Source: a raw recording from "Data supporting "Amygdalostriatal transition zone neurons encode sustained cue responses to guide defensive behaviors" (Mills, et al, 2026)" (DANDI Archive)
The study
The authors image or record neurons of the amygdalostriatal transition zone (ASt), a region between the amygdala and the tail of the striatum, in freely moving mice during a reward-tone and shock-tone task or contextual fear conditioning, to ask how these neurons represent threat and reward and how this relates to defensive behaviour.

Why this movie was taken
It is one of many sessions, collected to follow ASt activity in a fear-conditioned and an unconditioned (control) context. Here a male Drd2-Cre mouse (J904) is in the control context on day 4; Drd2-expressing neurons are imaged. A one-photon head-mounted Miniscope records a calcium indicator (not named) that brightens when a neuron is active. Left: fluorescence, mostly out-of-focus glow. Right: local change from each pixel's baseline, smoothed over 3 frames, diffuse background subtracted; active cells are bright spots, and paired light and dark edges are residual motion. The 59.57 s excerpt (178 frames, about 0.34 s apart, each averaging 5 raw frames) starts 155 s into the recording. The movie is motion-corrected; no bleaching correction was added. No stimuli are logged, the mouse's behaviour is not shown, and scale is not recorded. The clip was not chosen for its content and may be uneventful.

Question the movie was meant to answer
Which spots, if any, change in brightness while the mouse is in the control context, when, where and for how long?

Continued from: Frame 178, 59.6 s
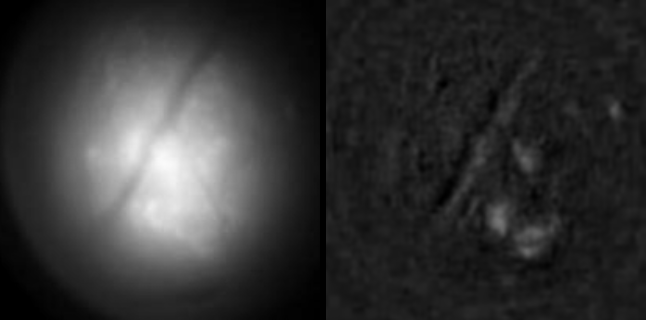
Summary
Drd2-expressing ASt neurons, probably mostly spiny projection neurons as elsewhere in striatum, likely fire when converging excitatory input overcomes their hyperpolarised rest. Spiking admits calcium, and the indicator reports each burst with a slow decay. Here the population stayed sparsely active, but much of the activity came from the same scattered somata returning in fixed places. The round cell across the large vessel fired about six times (5.7, 7.1, 10.8, 20.5, 34.3 and 53.2 s). Its neighbour, the first cell seen, was active at the start and at 2, 21.5, 24 and 47 s. The cell at the large vessel's lower end fired at 19, 21.5, 25 and 50 s. The thin-vessel soma fired weakly at 3.4 s and intensely at 20.9–22 s, and the one beside the large vessel flashed at 1.0 s, fired strongly at 46.4–48 s and again near 56 s. The brightest cell loaded at 27.3 and 30.3 s and cleared to a trace by about 41 s. Activity was busiest at about 20–30 s and nearly absent at 40–42 s. No wave was evident.

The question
Largely answered for when, where and how long. About two dozen sites changed brightness, usually for one to three seconds at a time. The clearest are the thin-vessel soma (20.9 s), the brightest cell (27.3 s, still visible at 35.0 s), the soma beside the large vessel (46.4–48.8 s) and the recurring round cell. Their return to the same places while vessel or lens-edge signals changed makes firing the best explanation. The angular patch by the thin vessel and the site low between the vessels also recur, so they probably contain defocused cells. The ring and the small spots that appear only with vessel or edge changes remain uncertain. Many of the same sites were also active in a clip from this mouse's conditioned-context session. Without behaviour or stimuli, and with one minute from each session, the activity cannot be tied to context or safety.

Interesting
1. Cells cleared calcium at different, repeatable rates. The brightest cell decayed with a time constant near 3 s after both its loadings, and 2.8 s in the conditioned-context clip; the round cell took about 1 s after each of four bursts. One exponential fits the long decline at 31–41 s, so a large load with slow clearance explains it without tapering spiking. Buffering, indicator content or cell type could differ; cholinergic interneurons, some of which express Drd2, had a median somatic decay of 4.35 s with GCaMP6s elsewhere (PMC6338468). High confidence in the difference, low in the cause. Cell-type staining after combined electrophysiology and imaging would test this.

2. Its tail cleared within about a second while the soma stayed bright, after both loadings and again in the other session, suggesting faster calcium extrusion from a dendrite. Low to moderate confidence, since movement accompanied some of these events and a deeper cell could overlap. Two-photon imaging of sparsely labelled cells would separate them.

3. Both vessels repeatedly brightened and darkened, unrelated to measured sideways shift, and at 53.8 s the large one recovered while the thin one stayed dark (51.5 s shows both dark). Local changes in vessel diameter or blood volume could contribute, perhaps linked to arousal. Moderate confidence that the changes were real, low that they were vascular rather than depth or uneven movement. A blood-plasma dye or calcium-independent fluorophore, with head-motion and pupil recordings, would distinguish these.

